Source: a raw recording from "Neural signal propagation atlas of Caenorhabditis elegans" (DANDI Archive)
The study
The authors activate single head neurons with light in immobilized, awake C. elegans while imaging calcium across the head, to map how activity passes between neurons and compare this with the anatomical wiring.

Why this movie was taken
It is one of many recordings collected for the atlas, not chosen for what it shows. An L4 larva of wild-type background (AML462) expresses nuclear GCaMP6s (brighter = more calcium) and the light-activated actuator GUR-3/PRDX-2 throughout its neurons. Small spots are neuronal nuclei; much larger blobs are probably not neurons. Left: fluorescence. Right: change against the first 7 s, orange up, blue down, saturating at +/-100%, each frame averaged with the one before; movement gives paired orange and blue edges. Two-photon pulses are aimed at VB2 (7.4 to 7.9 s; 47% from left, 56% from top of each panel) and OLQV (38.1 to 38.6 s; 46%, 23%). A drawn ring marks the aim from 3 s before a pulse, red during it; a flash only during a pulse may be artefact. Each frame is a maximum projection of about 25 planes, 2 per second, for 59 s, so depth is lost. No motion or bleaching correction; scale not recorded; view may be rotated or mirrored.

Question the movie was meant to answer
Does calcium change in the targeted neuron or in other neurons after each pulse, and if so where, when and in which direction?

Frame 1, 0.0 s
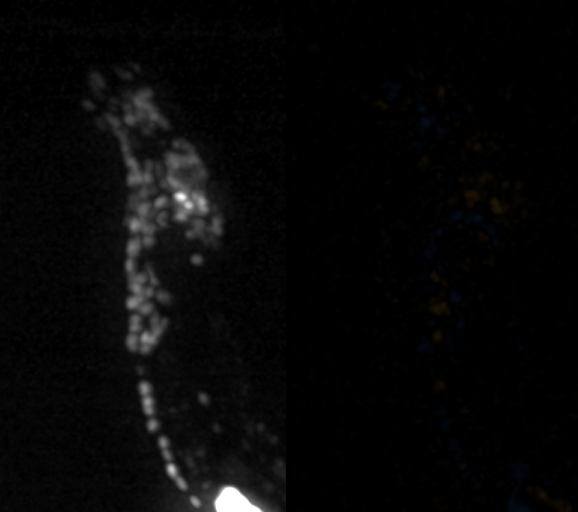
This is the head nervous system of an immobilized, awake L4 worm. The nose is toward the top, and the ventral side is marked by the chain of motor neuron nuclei running back as the ventral nerve cord. Neuronal nuclei crowd the head ganglia around the nerve ring, where most head synapses form. The arched dark gap behind them is probably the pharynx's terminal bulb; the very large bright body farther back is probably not a neuron.

These neurons signal mainly by graded voltage changes, passed on through chemical synapses, gap junctions and neuropeptides. Calcium entry follows depolarization, and nuclear GCaMP6s reports it with some delay. Light acting through GUR-3/PRDX-2 should excite first VB2, a cholinergic motor neuron of the forward-locomotion circuit, in the ventral ganglia, then OLQV, a mechanosensory neuron aimed at in the anterior ganglion.

Neither has been stimulated yet in this clip. The clip is cut from a longer recording, however, so the network may be spontaneously active or still recovering from earlier events. A few nuclei in the more dorsal head cluster outshine their neighbours, from higher calcium or stronger expression; one frame cannot say which. Change against baseline is weak, with slight increases in that cluster. The decreases arching around the presumed bulb look more like slight tissue movement than coordinated firing.

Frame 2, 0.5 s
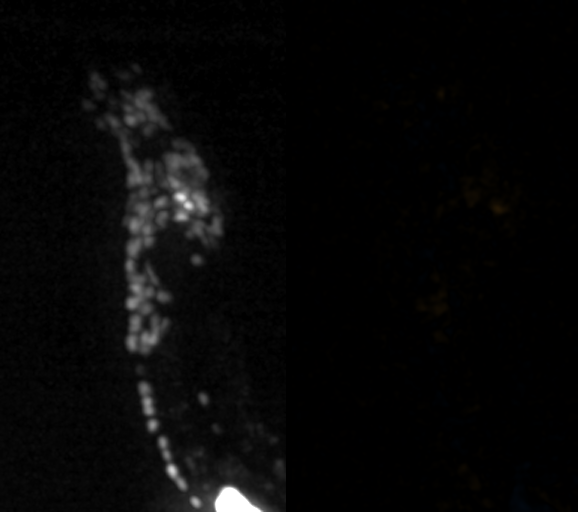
The network stays at rest, with no neuron visibly switching state in this half second and VB2 not yet stimulated. The nuclei hold their places and nearly their brightness. The small differences among the brightest dorsal nuclei are no larger than frame-to-frame flicker, which fits nuclear GCaMP6s following calcium too slowly to register much in one step.

The decreases arching around the presumed terminal bulb have almost gone. Such a brief change along a tissue edge supports slight movement over inhibition of the neurons there, although averaging with the previous frame also softens it.

Weak increases remain in the dorsal cluster and in the ventral ganglia near VB2. Since they are measured against the whole first 7 s, they may mean only that these cells start slightly above their own average, from slowly falling spontaneous calcium or from bleaching. Any later VB2 response must therefore exceed this small drift.

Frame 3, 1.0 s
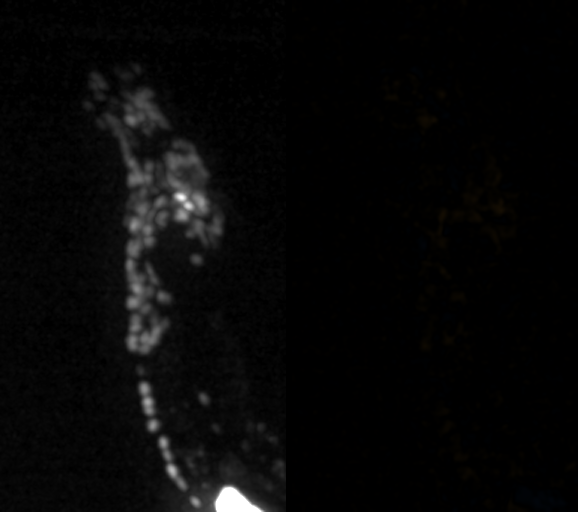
The network is still at rest: no nucleus clearly brightens or dims beyond its flicker, and the brightest pair in the dorsal cluster keeps its lead over its neighbours. One second is too short to separate stable resting calcium or stronger expression from a calcium signal falling slowly, because nuclear GCaMP6s takes seconds to decay.

The weak increase among the ventral ganglia near VB2 has faded and broken into scattered traces, while equally faint ones now appear in the anterior ganglion and along the front edge of the presumed terminal bulb. Signal that moves among cell groups this quickly, in thin streaks along nuclear borders, is more likely slight tissue movement and noise than activity passing between neurons. Some posterior ventral nuclei also change outline slightly, which fits small shifts of the tissue. VB2's surroundings therefore show no sustained calcium rise before its pulse.

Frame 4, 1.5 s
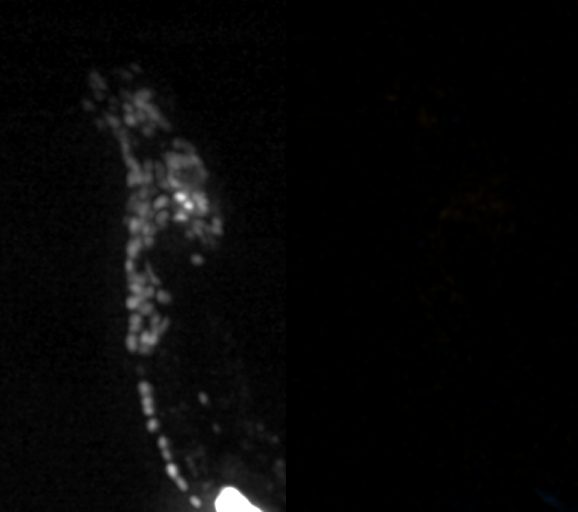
The head network is still at rest. The brightest dorsal pair keeps its lead, and the nuclei around VB2's position show no clear rise or fall. The scattered increases in the anterior and ventral ganglia have mostly faded, as expected of noise and small tissue shifts. The weak increase in the dorsal cluster persists but is shrinking, which fits either a slow decline in spontaneous calcium or bleaching.

At the rear of the ventral ganglia, a few nuclei look slightly brighter and more merged, while the faint nucleus just behind them dims. Neighbours changing together in outline and brightness suggest that the tissue is shifting slightly between imaging planes, though a small calcium change in one cell cannot be excluded from a single step. The decrease beside the large, probably non-neuronal body follows its edge, so it probably reflects movement too. Immobilization thus leaves some residual motion, which a response to VB2's pulse will have to outlast.

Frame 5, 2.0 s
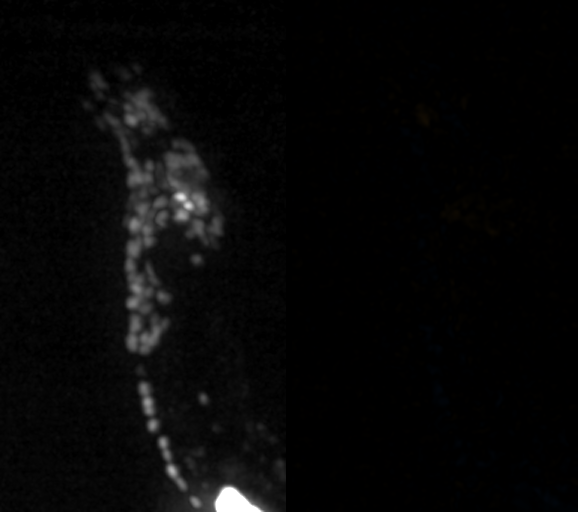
The head network is still at rest, and no neuron near VB2's position makes a sustained change. The rear ventral nuclei that looked brighter and more merged at 1.5 s have dimmed back within half a second. Nuclear GCaMP6s usually decays over seconds, so this quick reversal favours the earlier reading of tissue slipping between imaging planes over a calcium transient.

Very faint decreases now run from the rear ventral ganglia along the ventral nerve cord, while the cord nuclei keep their spacing and order. Many motor neurons dipping together could mean a shared fall in drive, but at this size a slight shift in depth or position is more likely.

The dorsal cluster's increase persists, now narrower and patchier, and its brightest pair keeps its lead. A slow decline from a higher start, or bleaching, still explains this. The small increase in the anterior ganglion remains too weak to call activity.

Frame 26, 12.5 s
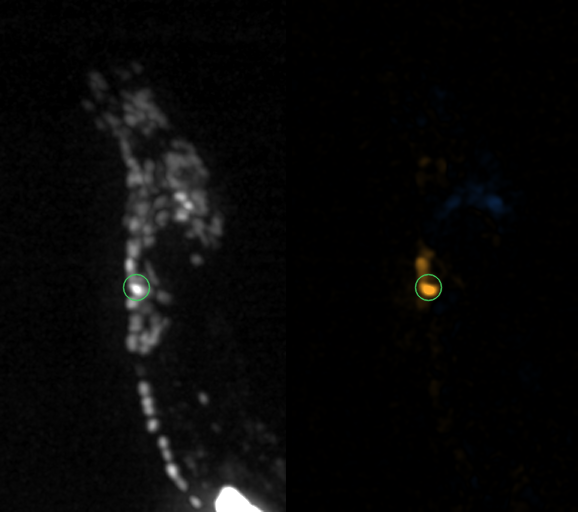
VB2 is now responding: calcium in its nucleus began to climb about 1.5 s after the pulse and has reached about 2.6 times baseline, making it one of the brightest in the ventral ganglia. A brief flash during the pulse had gone by the next frame, so it was probably laser artefact and separate from this rise. GUR-3/PRDX-2 probably acts through slow signalling that keeps VB2 depolarized after the light ends, while slow nuclear reporting stretches the rise.

The nucleus just anterior to VB2 rises too, from about 10 s, and has nearly doubled, passing each level about 1 s after VB2. In other work, AVB forward interneurons couple to B-type motor neurons through gap junctions [PMC2694797], so shared electrical pathways could carry excitation, but a weaker direct response or shared input could lag in the same way. A fainter increase farther forward is too new to interpret.

A few nuclei of the dorsal cluster are losing calcium: one is about 40% below baseline and one of the brightest pair about 17%, while others between them stay level. Bleaching or movement should not pick out single cells. The fall was under way before the pulse, so VB2 did not start it.

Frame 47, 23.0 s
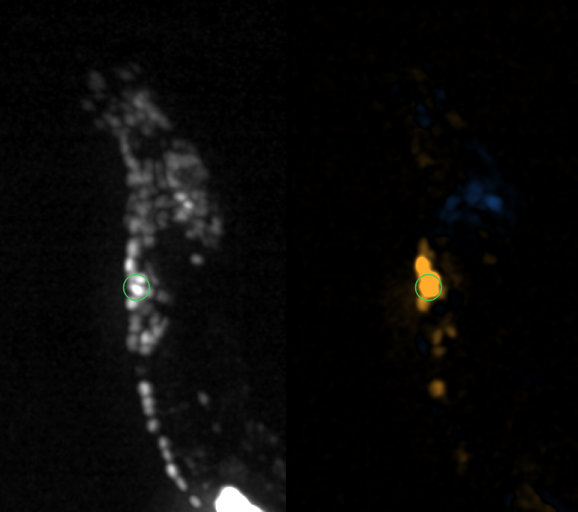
VB2 remains strongly active about 15 seconds after its pulse: its signal reached the recording's display limit by about 14 s, and the saturated area has since stopped growing and shrunk a little, which fits a plateau near or just past its peak. The light pulse was brief, so GUR-3/PRDX-2 signalling probably outlasts it, perhaps helped by slow calcium clearance.

The response now includes neighbours. The nucleus just anterior to VB2 has about tripled, a second nucleus beside VB2 rose steeply at about 14 to 17 s, and one just behind has nearly doubled, though VB2's glare may add to the last two. The first separate nucleus of the ventral nerve cord began to rise at about 14 s and is raised by over 50%, too far away for glare, while the cord nuclei just behind it stay level. Gap junctions or shared premotor input could recruit it, but spontaneous activity remains possible. Two rear ventral ganglion nuclei are also up by 40 to 50%, more than the brief flicker that unresponsive nuclei share.

The dorsal fall has deepened, to nearly 60% in one nucleus and 35% in one of the brightest pair, with adjacent nuclei unchanged. This selectivity excludes uniform bleaching and makes movement unlikely, leaving a slow decline in those neurons or inhibition.

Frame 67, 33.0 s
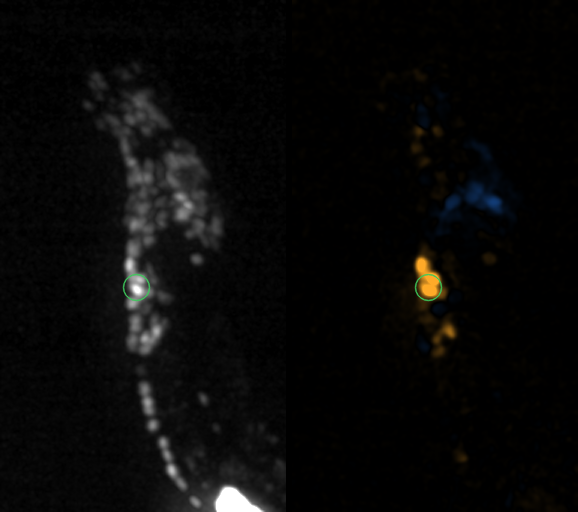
VB2 is starting to recover about 25 seconds after its pulse, while its calcium remains well above baseline. The saturated core has shrunk to about half its earlier area, and a second raised nucleus beside VB2 now separates from its glare. GUR-3/PRDX-2 drive is probably waning, with calcium pumps now outpacing entry. The nucleus just anterior has eased only slightly.

Nearby responses are diverging. The nucleus just behind VB2 has lost more than half its increase, as expected of its own recovery or of less glare, and the first separate cord nucleus is back near baseline, so its rise was transient, lasting roughly 15 s. In contrast, one rear ventral ganglion nucleus has climbed steadily over this interval to about double its baseline, and a cord nucleus farther back is up by about 40%. These sustained rises exceed the flicker and cannot be tissue shift alone; late recruitment or spontaneous activity could explain them.

Two small nuclei at the rear of the anterior ganglion have also risen by about 70 to 85%, before any light is aimed at OLQV, so they must be acting spontaneously or downstream of earlier events. The dorsal fall is levelling off at about two thirds in one nucleus and 40% in one of the brightest pair. The network is thus not at baseline before OLQV's pulse.

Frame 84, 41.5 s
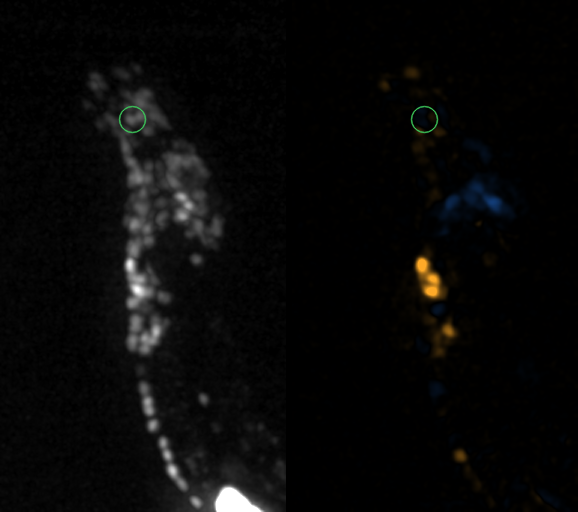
OLQV has not clearly responded about three seconds after its pulse: calcium at its aimed site stays slightly below baseline, whereas VB2's site was already raised at this delay. Its GUR-3/PRDX-2 drive may be weaker or slower, or the light may have missed the nucleus. A nucleus at the edge of the aim has begun to creep up, by about 30%, which is close to its flicker. Two small nuclei nearer the nose have strengthened within one to three seconds of the pulse, but they are dim and one was faintly raised beforehand, so spread from OLQV is not established.

VB2 keeps recovering, probably as calcium is pumped out. Its nucleus has dimmed, and the merged signal now resolves into two raised spots at its position, with the anterior neighbour still nearly three times its baseline. That neighbour's slower decline suggests its own sustained activity rather than VB2's glare.

One ventral cord nucleus farther back has kept climbing, to about 70% above baseline, while the cord nuclei just ahead of it are level, so this is probably a real rise; it began before OLQV's pulse. The first separate cord nucleus has slipped about a quarter below baseline. The dorsal nuclei that fell remain low, with no sign of a response to OLQV.

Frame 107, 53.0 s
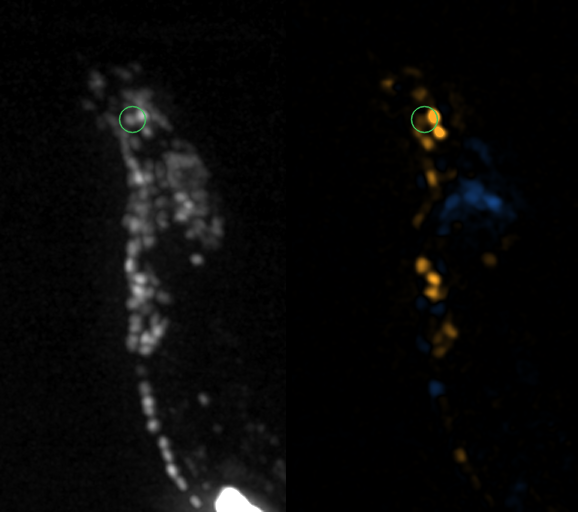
The anterior ganglion around OLQV has become active: calcium at the targeted site and at a nucleus on the dorsal edge of the aim began a clear rise about 5 s after the pulse. The quiet at 41.5 s was thus a delay. The edge nucleus has reached nearly four times its baseline, against about 1.7 times, with flicker, at the targeted site. A dim nucleus just behind surged later, from about 46 s, though it was already partly raised before the pulse. Since the strongest rise is slightly off the aim, OLQV may be the edge nucleus, or nearby neurons may be responding to stray light or to OLQV's output.

Other nuclei joined in: one nearer the nose doubled, and one distinct ventral nucleus just behind the nerve ring climbed more gradually to about double. In other work, OLQ neurons share gap junctions with RIH and nose touch excites RIH through them [PMC3145979], so electrical spread is plausible, but identities are unlabelled and spontaneous activity remains possible.

VB2 and its anterior neighbour have both dimmed further, so that neighbour is now recovering too. Within the dorsal cluster, the nucleus that fell most is steady, but one of the brightest pair and a nucleus ahead of it have fallen further since about 46 s. That late drop accompanies the anterior rise and could be inhibition or independent decline.

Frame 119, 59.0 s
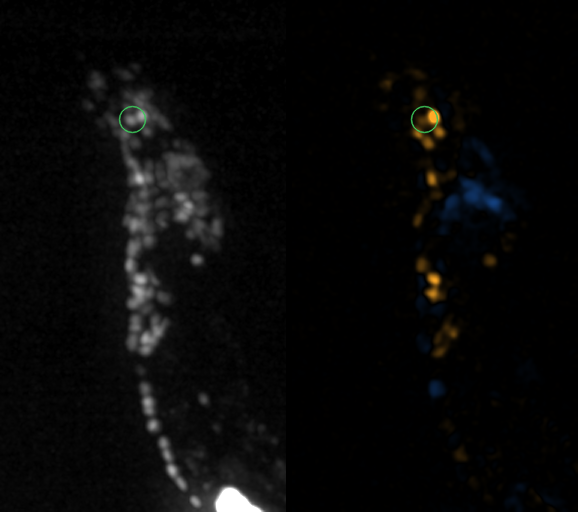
The anterior ganglion is still active about 20 seconds after OLQV's pulse, but its two strongest nuclei have parted: the one nearest OLQV's aim stays more than three times its baseline, while the one just behind has dropped from about +260% to about +145%. Different decay rates suggest separate cells clearing calcium or losing drive independently. OLQV's targeted site remains moderately raised through rapid flicker, with no clear recovery, and the ventral nucleus behind the nerve ring stays about doubled.

Around VB2, the anterior neighbour and VB2 itself have dimmed to a similar level, about 60% above baseline some 50 seconds after the pulse. The second spot beside VB2 has not declined and remains more than doubled, which supports a separate neuron with slower clearance or lingering drive. The first clear ventral cord nucleus, the one that rose after VB2's pulse, sits steadily about 40% below baseline. It has not moved, and the cord nuclei just behind it are near baseline, so bleaching or displacement fits poorly; an undershoot, suppression or independent decline remain possible.

The dorsal nuclei stay low, with one ahead of the brightest pair still falling. Both targeted regions thus gained calcium, but synaptic spread from either target remains unproven.

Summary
The worm's head neurons signal by graded voltage, and nuclear GCaMP6s reports the resulting calcium slowly. Before any pulse in this clip most nuclei were steady apart from flicker, but a few dorsal cluster nuclei were already losing calcium. VB2's pulse (7.4 to 7.9 s) gave a one-frame flash, probably artefact, then a delayed calcium rise from about 9.5 s that reached the display limit by about 12 to 14 s. VB2 stayed near it for about 20 s, then declined to about 60% above baseline at 59 s, probably because GUR-3/PRDX-2 signalling outlasts the light and calcium clears slowly. The anterior neighbour followed by about 1 s, a second nucleus beside VB2 rose steeply at about 14 to 17 s, and the first clear cord nucleus rose from about 14 s and was back by 33 s. One rear ventral and one cord nucleus climbed slowly until about 35 to 45 s. After OLQV's pulse (38.1 to 38.6 s), its site stayed quiet for about 5 s; then the anterior ganglion rose, with a ventral nucleus behind the nerve ring, and stayed active to the end. In the dorsal cluster, one nucleus lost about 70% and one of the brightest pair about 50%, while others beside them did not change.

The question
The movie answers this partly. Calcium rose at VB2's position about 1.5 s after its pulse ended, and several ventral nuclei followed over the next 1 to 10 s. OLQV's site also rose, after about 5 s, to roughly 1.7 times baseline, but a nucleus at the edge of the aim rose more, to nearly four times, so which one is OLQV is uncertain. Other target sites in this dataset also show a brief flash and then a rise several seconds later, so such delays fit direct stimulation. The clearest falls were in dorsal cluster nuclei; they began before either pulse, although two deepened again after about 46 s. The first cord nucleus rose and then fell below baseline. Some nuclei, including two near OLQV, rose between the pulses with no obvious trigger. One pulse per target, depth lost in projection and ongoing activity mean that neither synaptic spread nor inhibition is shown.

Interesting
1. The anterior neighbour passed the same relative levels about 1 s after VB2. VB2 could excite it, directly or through shared partners, though a weaker direct response to stray light would also lag. Confidence in the lag is moderate. Single-plane traces, repeated pulses aimed beside VB2, and mutants lacking gap junctions or transmitter release would separate these.

2. Two spots lie at VB2's site. One responded first and fell to about 60% above baseline; the other rose later and was still more than doubled at 59 s. Different time courses make two neurons likely, the second with slower clearance or persistent drive. Confidence is moderate, because VB2's glare hides the second early on. Depth-resolved imaging with identity labels would test it.

3. The first clear cord nucleus was over 50% above baseline at 23 s and about 40% below from 53 s, without moving and while the cord nuclei just behind it stayed near baseline. It is probably one neuron, first recruited and later falling silent or being suppressed. That the change is real is fairly clear; its link to VB2 is a low-confidence guess. Unstimulated controls and repeated VB2 pulses would help.

4. Single dorsal cluster nuclei lost half or more of their signal while neighbours stayed level, so calcium decline explains it better than bleaching or movement. The fall could be recovery from activity before this clip. A calcium-insensitive reference fluorophore and the preceding minutes of recording would test it.

